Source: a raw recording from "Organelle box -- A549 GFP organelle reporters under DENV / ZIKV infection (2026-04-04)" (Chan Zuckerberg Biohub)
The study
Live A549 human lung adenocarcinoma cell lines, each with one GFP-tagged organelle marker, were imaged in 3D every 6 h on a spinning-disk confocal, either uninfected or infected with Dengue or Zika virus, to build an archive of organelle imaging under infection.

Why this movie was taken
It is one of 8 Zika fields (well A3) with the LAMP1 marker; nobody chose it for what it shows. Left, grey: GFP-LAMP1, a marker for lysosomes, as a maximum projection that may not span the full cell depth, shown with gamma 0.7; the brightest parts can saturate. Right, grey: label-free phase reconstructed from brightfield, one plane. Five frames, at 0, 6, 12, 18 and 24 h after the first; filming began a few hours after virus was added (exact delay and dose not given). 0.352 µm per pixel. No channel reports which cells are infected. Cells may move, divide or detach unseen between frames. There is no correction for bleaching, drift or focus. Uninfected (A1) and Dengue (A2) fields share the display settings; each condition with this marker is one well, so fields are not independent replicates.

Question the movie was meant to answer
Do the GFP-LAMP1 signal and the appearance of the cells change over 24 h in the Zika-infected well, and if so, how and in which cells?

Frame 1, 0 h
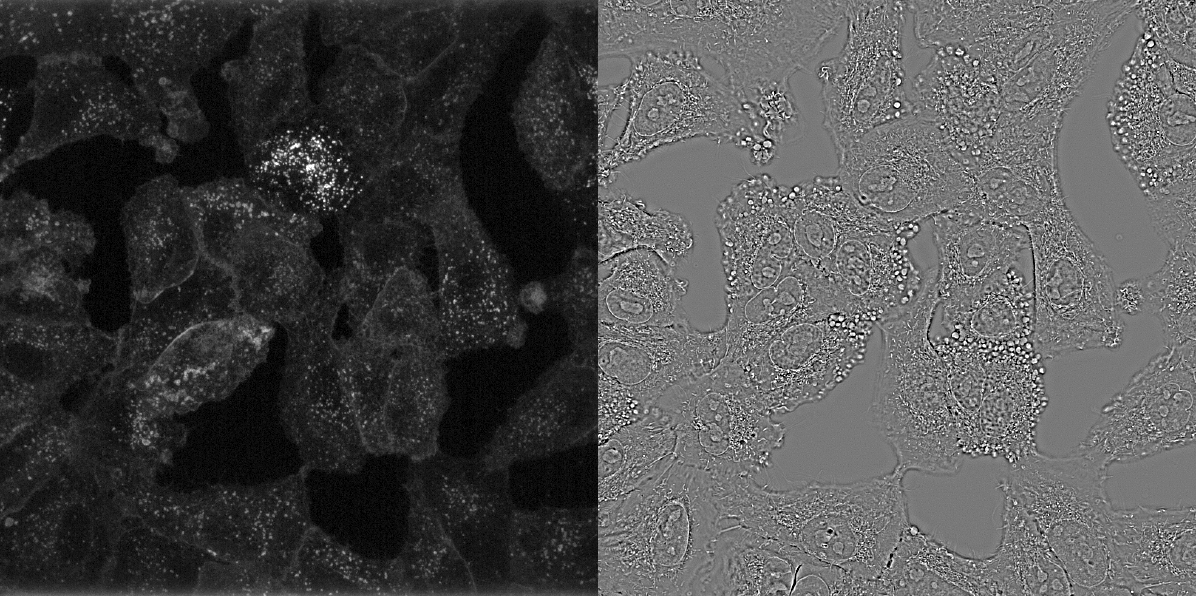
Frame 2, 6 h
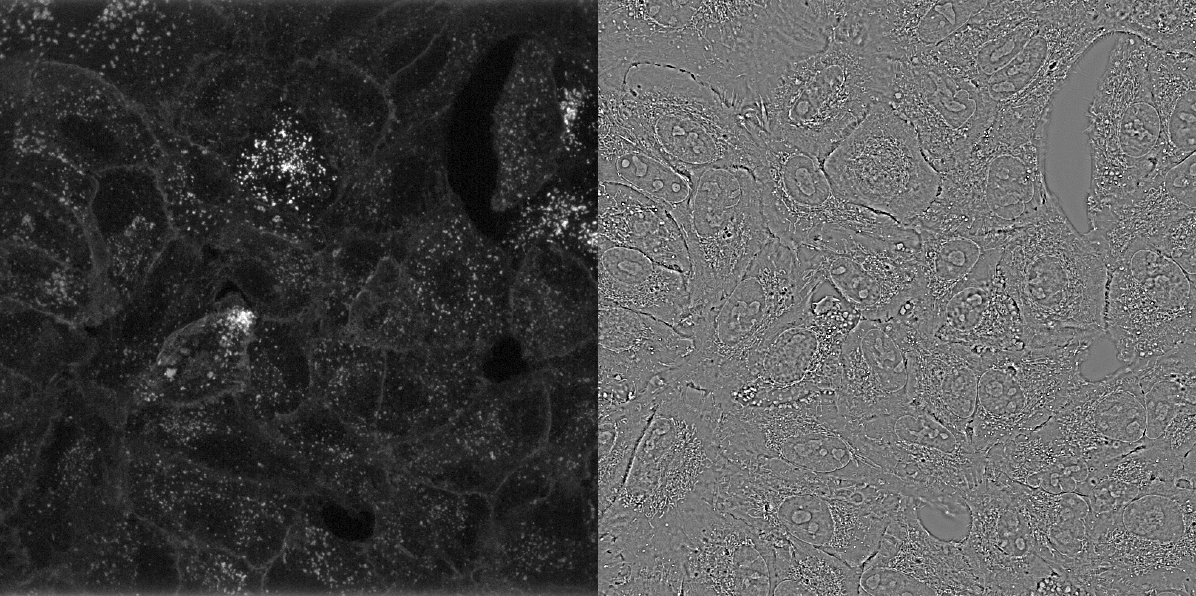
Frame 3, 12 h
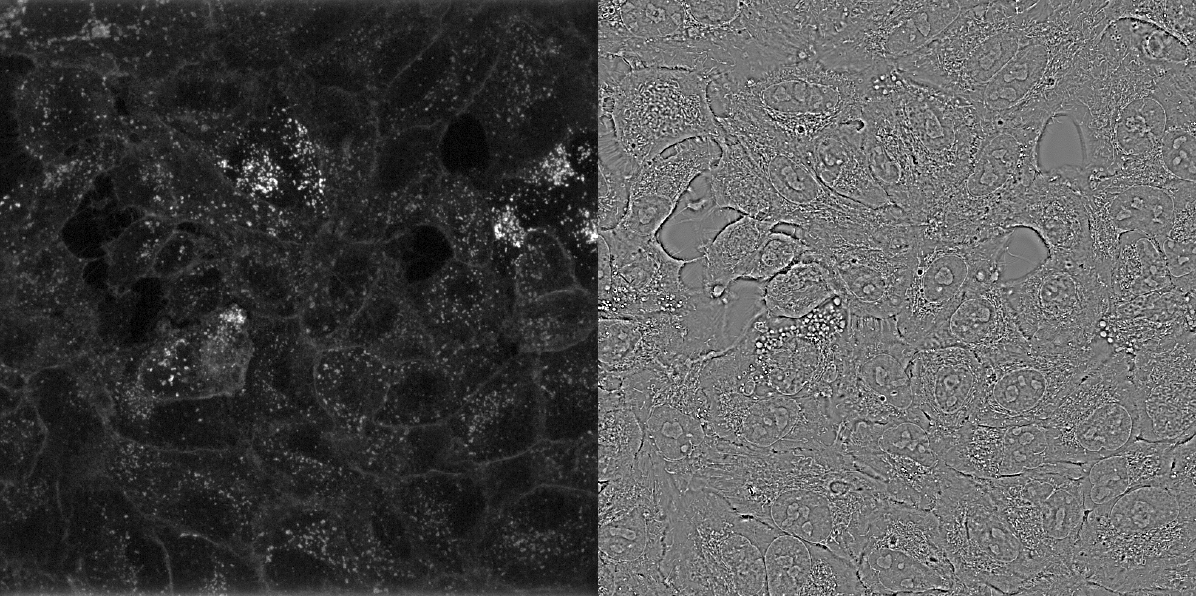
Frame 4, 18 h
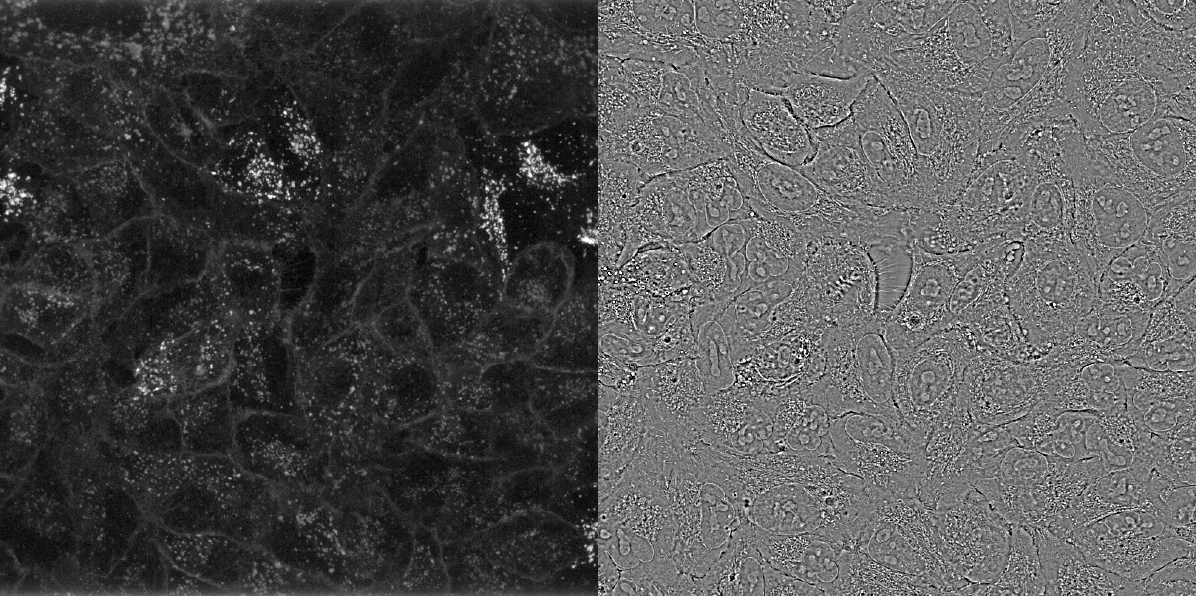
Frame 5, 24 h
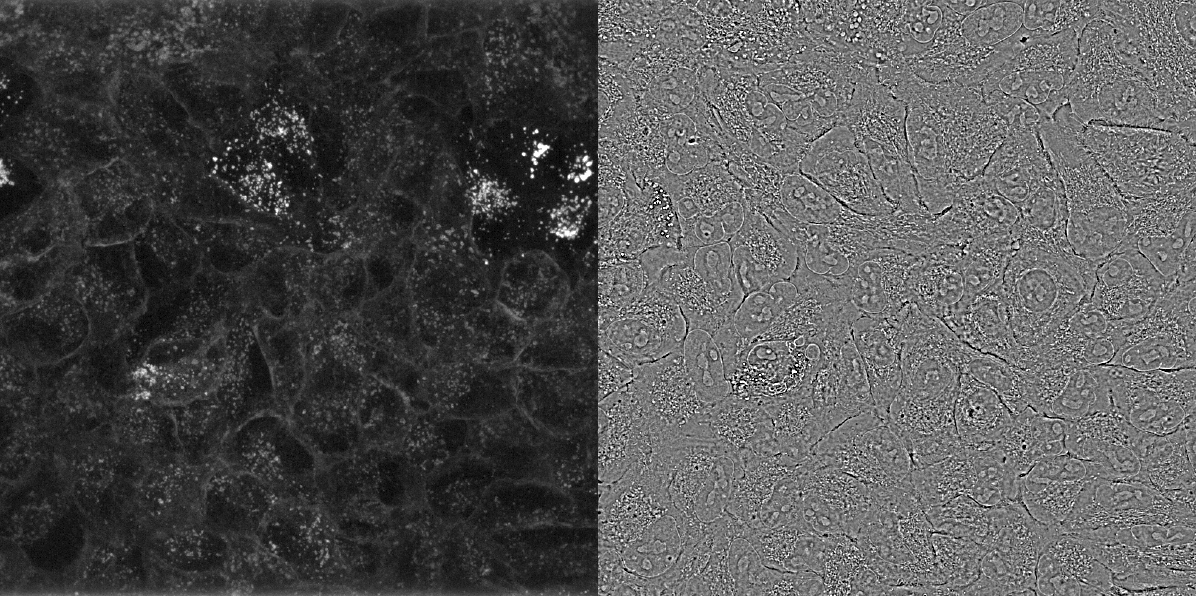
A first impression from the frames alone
Cells with the brightest lysosomes show little diffuse or border LAMP1. Seen: at 18-24 h, the areas around the brightest puncta at the right margin look darker than neighbouring cells and lack clear LAMP1 outlines, although phase shows cells there rather than gaps. The central bright cell also has dark spaces between its puncta. Ordinary cells show the reverse: dim puncta, diffuse haze and outlined borders. Known: strong LAMP1 overexpression often sends extra protein to the surface. Inference: these cells may deliver GFP-LAMP1 to lysosomes more efficiently, degrade it more slowly, or have less acidic lysosomes that preserve GFP. The bright bodies could instead be autofluorescent material or ingested fluorescent debris in cells with little GFP-LAMP1. No note has separated these options.

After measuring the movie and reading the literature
Some bright-lysosome cells lack the usual LAMP1 haze
In lung cells carrying a glowing lysosome marker, a few of the cells with the brightest lysosomes have much less of the faint overall glow than their neighbours, and two of them seem to pass this on when one cell becomes two, but the cause is untested and may be a marker difference between cells or natural glow, with no sign that the virus is responsible.

The cause could not be tested: the archive has no second excitation channel, antibody, surface stain or tag sequence, and does not say how the line was made. The general rule the first reader proposed also fails. Across cell areas, brighter dots go with more haze, the left bright cell in this movie has ordinary haze in all three frames where it was detected, and 6 of 7 bright clusters in DENV_1 at 0 h have above-typical haze.

What survives is narrower. A few bright-dotted cells, about six or seven across four movies, have low haze. At 18-24 h the bright group at the right margin lies in a dark island although phase shows nuclei and granular cytoplasm there. Against matched ordinary clusters in the same frame, none of 47 is as dark at 18 h, and at most 2 of 49 at 24 h. Over the whole movie 11 of 21 bright cluster-frames are in the lowest 5% of controls and 17 of 21 in the lowest quarter, though these are repeats of about three cell groups and the exception. The central cell is weak evidence at 0-6 h and mixed later.

Cells beside empty space avoid light from neighbours. In ZIKV_1 one outer sheet reads 8, like the gap, against 38 in an ordinary thin sheet. A Dengue-well cell reads about 20 against a gap of 9, so haze is reduced there, not absent.

A maximum projection could contribute: its depth is uncertain, it adds neighbours' haze, and crowded dots saturate it. Ordinary nuclei can be as dark as 28. It does not readily explain the dark cytoplasm and the thin-sheet comparison. The gamma display was undone, and haze is unsaturated. Lost borders were judged by eye only.

The state appears in three of five other movies (Zika twice, Dengue once). The two uninfected fields lack equally bright cells, so they say nothing about a virus effect. Two lineages became two cells that both kept bright dots; no division was filmed. Their total dot signal stayed flat over 24 h, which fits a stable store at least as well as steady expression.

I judge an inherited sub-line with a different tag or expression most likely (50%, inferred), then autofluorescent or ingested material (25%), a natural trafficking or acidity difference (15%) and depth or thinness (10%). The nearest paper opened shows that depleting sorting factors raises surface LAMP1, the opposite direction (PMC13193097); mixed reporter pools are known (PMC12346671). What is left as new is the description. A second excitation channel and an antibody on these cells would decide; until then, exclude them when averaging lysosome brightness.

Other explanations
1. Autofluorescent lysosomal or ingested material in cells with little or no GFP-LAMP1 (about 25%). FOR: gap-level lamella in 1 of 2 cells measured beside a gap; total puncta signal flat through both one-to-two transitions, as for a stable store. AGAINST: the other cell beside a gap keeps weak haze (about 20 against 9); puncta have ordinary lysosome shape. Test needed: second excitation channel; not available.
2. Natural trafficking, pH or degradation difference with the same reporter (about 15%). FOR: LAMP1 passes through the surface and its surface share can be shifted (PMC13193097). AGAINST: no direct evidence. Test needed: surface stain, pH dye; not available.
3. Thin regions, nuclei or incomplete projected depth as the whole cause (about 10%). FOR: ordinary nuclei reach 28-36; some frames show no difference; depth of the projection unknown. AGAINST: thin ordinary lamella 38 against 8; dark islands include cytoplasm.
4. Display scaling or saturation: rejected, as haze is in the unsaturated range and controls share the frame.
5. Virus effect: no support; present at 0 h, rare, one well each; not excluded.

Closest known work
Nearest opened: PMC13193097 (passages read). Newly made GFP-LAMP1 reaches lysosomes mainly through the plasma membrane, and loss of Arl8b or TBC1D9B raises surface LAMP1. Same: the surface/lysosome balance of LAMP1 can shift. Differs: induced by depletion and in the opposite direction. 
PMC12346671 (passages read): knock-in reporter pools contain random integration and clonal heterogeneity, with about two-fold brightness for two tagged copies. Same: reporter pools are mixed. Differs: TSPAN8 T2A-GFP, not localisation.
Left as new: only the description of lysosome-only bright cells in this A549 line.
Openings seen, not opened: PMC11809577, PMC11868546 (LAMP1 routes to lysosomes); PMC8973892 (autofluorescent granules in microglia, precedent for rival 1).

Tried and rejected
The claimed general inverse relation: rejected, correlation positive. First rings were compared only with the whole field and gave no clear difference in several frames; replaced by matched ordinary clusters, which sharpened 18-24 h but left 0-6 h of the central cell, and ZIKV_6 at 24 h, weak. Two of six hand patches at 18 h fell on puncta. Puncta totals cannot separate GFP from autofluorescence, and the first threshold exaggerated the DENV_1 fall (329->133k, against 385->215k at the lower threshold). The uninfected fields cannot serve as a strict negative because no equally bright cell was found. No search hit described lysosome-only versus surface LAMP1 cells in one line or autofluorescent A549 lysosomes.

